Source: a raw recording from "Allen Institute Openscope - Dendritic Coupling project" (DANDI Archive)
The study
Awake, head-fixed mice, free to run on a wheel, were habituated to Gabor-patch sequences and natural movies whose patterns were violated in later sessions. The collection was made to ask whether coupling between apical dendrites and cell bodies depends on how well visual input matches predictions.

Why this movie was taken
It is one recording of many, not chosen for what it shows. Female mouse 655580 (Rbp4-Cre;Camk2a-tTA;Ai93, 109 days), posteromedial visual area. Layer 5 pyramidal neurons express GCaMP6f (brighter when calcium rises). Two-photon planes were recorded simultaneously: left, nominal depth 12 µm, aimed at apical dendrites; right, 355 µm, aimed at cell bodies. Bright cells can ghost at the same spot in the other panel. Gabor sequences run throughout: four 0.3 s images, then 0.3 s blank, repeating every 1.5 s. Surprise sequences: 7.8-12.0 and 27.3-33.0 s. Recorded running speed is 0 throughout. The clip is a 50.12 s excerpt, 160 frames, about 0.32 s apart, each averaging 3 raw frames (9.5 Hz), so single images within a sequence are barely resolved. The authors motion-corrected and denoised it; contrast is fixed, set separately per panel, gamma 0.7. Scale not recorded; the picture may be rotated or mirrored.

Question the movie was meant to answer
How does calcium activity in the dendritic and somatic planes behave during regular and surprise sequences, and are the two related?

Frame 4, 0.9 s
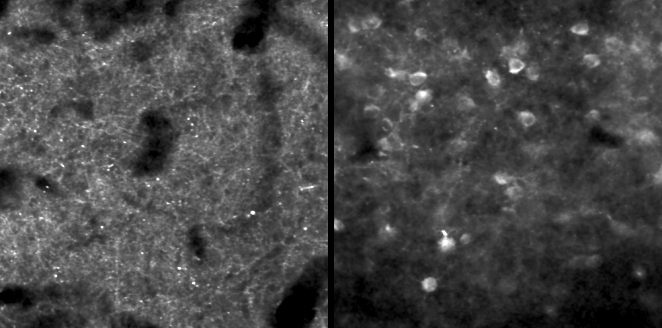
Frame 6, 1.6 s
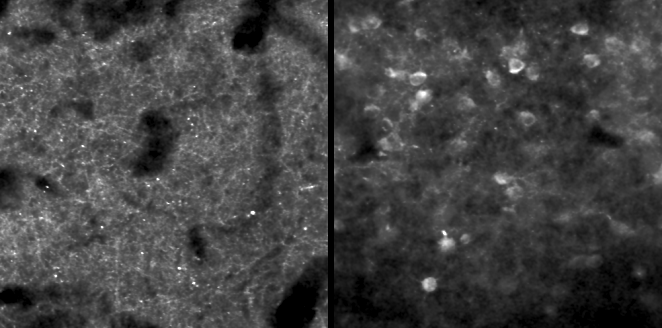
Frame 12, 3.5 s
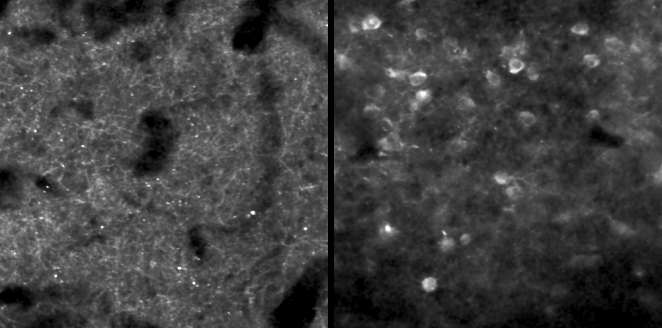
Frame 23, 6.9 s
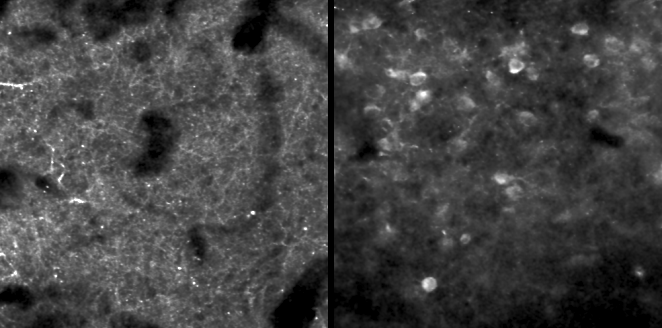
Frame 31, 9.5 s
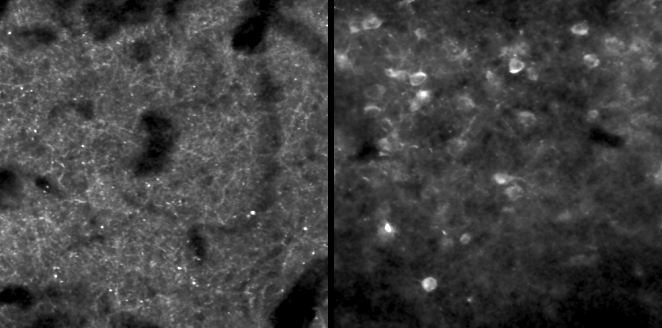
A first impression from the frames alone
One layer 5 soma flares close to the start of the Gabor sequence almost every time it fires. The notes treat this cell as intermittent. Both surprise windows begin at 7.8 s plus a whole number of 1.5 s periods, and their lengths (4.2 and 5.7 s) are whole sequences minus one blank. If sequences therefore start at 0.3, 1.8, 3.3 s and so on, the flares at about 0.3-0.6, 3.5, 5.0 (weak), 6.3, 9.5, 12.3-12.6, 15.4, 18.3-18.6, 22.7, 25.5, 45.4-45.7 and 46.7-47.0 s nearly all fall within about one frame of a start. The nearest starts are 0.3, 3.3, 4.8, 6.3, 9.3, 12.3, 15.3, 18.3, 22.8, 25.8, 45.3 and 46.8 s. This holds in regular sequences and in the one surprise sequence where it clearly fires (9.5 s). The cell may respond to the first image after the blank. A slightly early flare (25.5 s) would instead allow a response to the last image's offset or anticipation. On this clock 12.0-12.3 s is the blank, so the 12.3 s activity falls on the first resumed image and not 0.3 s after it. The flare times are seen; the sequence clock and visual drive are inferred, and the pattern was found after looking.

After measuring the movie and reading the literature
A neuron fires on the picture-sequence beat
In one clip, a deep-layer cell in a higher visual area lit up on about 15 of 33 repeats of a picture sequence, nearly always close to the start; five days later what looks like the same cell fired mostly mid-sequence, which suggests, but does not prove, that it answers particular pictures and not the start itself.

What could not be tested comes first: no stimulus table or image content was available, so the clock is rebuilt from the surprise windows and the cause is inferred.

Seen: one layer 5 cell in area PM fires on the beat of the Gabor sequence. All 13 events at the main threshold begin within a frame of the inferred start, and 13-14 of 15 at looser ones. It answers 15 of 33 sequences and skips 18. The best period is 1.5 s and the phase is the same in both halves of the clip. Averaging cannot make this, since frames sample the phases evenly; the plane mean and darkest pixels lack the rhythm, and unclipped pixels keep it. The excerpt is 50 s, chosen after looking, and an interval shuffle gives only p 0.03. The observation stands for this cell and clip.

It does not establish a cell that marks sequence starts. In the same field five days later, a cell of matching shape sits within 2 px of the predicted place. There 11 of 15 events come 0.4-0.9 s into the sequence and only 2 at the start. The difference holds at nine settings (p below 0.001), and each session keeps its own phase in both halves. Both clocks use the same rule, so an error in that rule would not create the shift. The simplest account is a receptive field meeting different pictures: in the sister study Gabor positions were redrawn each session and mean orientation varied by sequence, which would also explain skipped sequences. I put this at 70%.

Evidence against it: two other positions with events in both sessions kept roughly the same phase (1.42 and 1.30 s; 0.61 and 0.63 s), though on as few as four events. Day-114 locking is weaker. The redraw rule is not confirmed for this dandiset, and identity rests on position and shape. In the film session the cell's four clear events share one moment of the trial across two films, with only one trial of the second.

Latency is unresolved: fitted onsets average 0.07 s after the start, or slightly before it if stamps mark frame centres. Onset and anticipation cannot be separated by timing here.

Nearest known are sequence-locked single-ROI traces in V1 with this stimulus (PMC10192216) and element-selective V1 cells (PMC10849505). What is left as new is one putatively tracked PM cell with a different phase in two sessions. No paper on this dandiset was found.

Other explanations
(1) Post-blank onset or start-of-sequence response, any image: about 12%. For: day 109, and cell (22,40) stays near the start on both days. Against: 11 of 15 day-114 events of the target are mid-sequence. (2) Response to offset of the last image or late blank: about 7%. For: onset time uncertain by about 0.1 s, and some first-rise frames are stamped up to 0.15 s early. Against: mean fitted onset is about 0.3-0.4 s after that offset. (3) Anticipation: about 5%; not separable in time from (1) at 0.32 s averaging with a denoised movie; day 114 argues against. (4) Intrinsic rhythm near 1.5 s: about 3%. For: interval-shuffle p only 0.03. Against: best period equals the stimulus period on two days and is absent with films. (5) Artefact or chance: about 3%. Against: even phase sampling, no lock in plane mean or dark pixels. The denoiser could shift onset by about a frame (inference) but not create a 1.5 s lock in one cell.

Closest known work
Nearest: PMC10192216 (opened, passages): same stimulus family, L5 somata and tufts, single-ROI traces locked to the sequence, Gabors resampled between days; differs in V1 and other mice. PMC10849505 (opened, passages): L2/3 V1, ABCD gratings plus grey gap, cells selective for single elements (40.8% driven by one stimulus before training) and some ramping late in grey before any training; cells not tracked across days. PMC10860604 (opened, passages): same stimulus, cells tracked over days, pattern-violation indices; the passages read do not report a change in a cell's sequence phase. Left as new: only one putatively tracked PM L5 cell whose sequence phase differs by about 0.6-0.7 s between two sessions. PMC6974354: not opened, context only.

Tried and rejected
Population start lock: pooled other somata give A-to-blank counts 15,27,20,12,13 in the main movie (R 0.19) and no start preference in the other mice; day 114 is slightly high in A (23,11,11,15,16). A few other main-movie cells do lean to the start: (22,40) n 9-10, R 0.61-0.73, p 0.005-0.035; (257,258) and (299,137), n 4 each, all uncorrected, so the target may not be alone. The dendritic plane mean ranks in the top 1.5% of periods at 1.5 s: possibly a real stimulus signal, not pursued. A tuft partner: a dendritic-plane spot at (97,75) correlates 0.65 and exceeds its own single-site null (24.9 against a 99th percentile of 7.5), but it was picked from the whole field and the field-wide maximum is within the null (25.6 against 95th percentile 39.6), so no claim. General phase change across sessions in other cells: not shown.

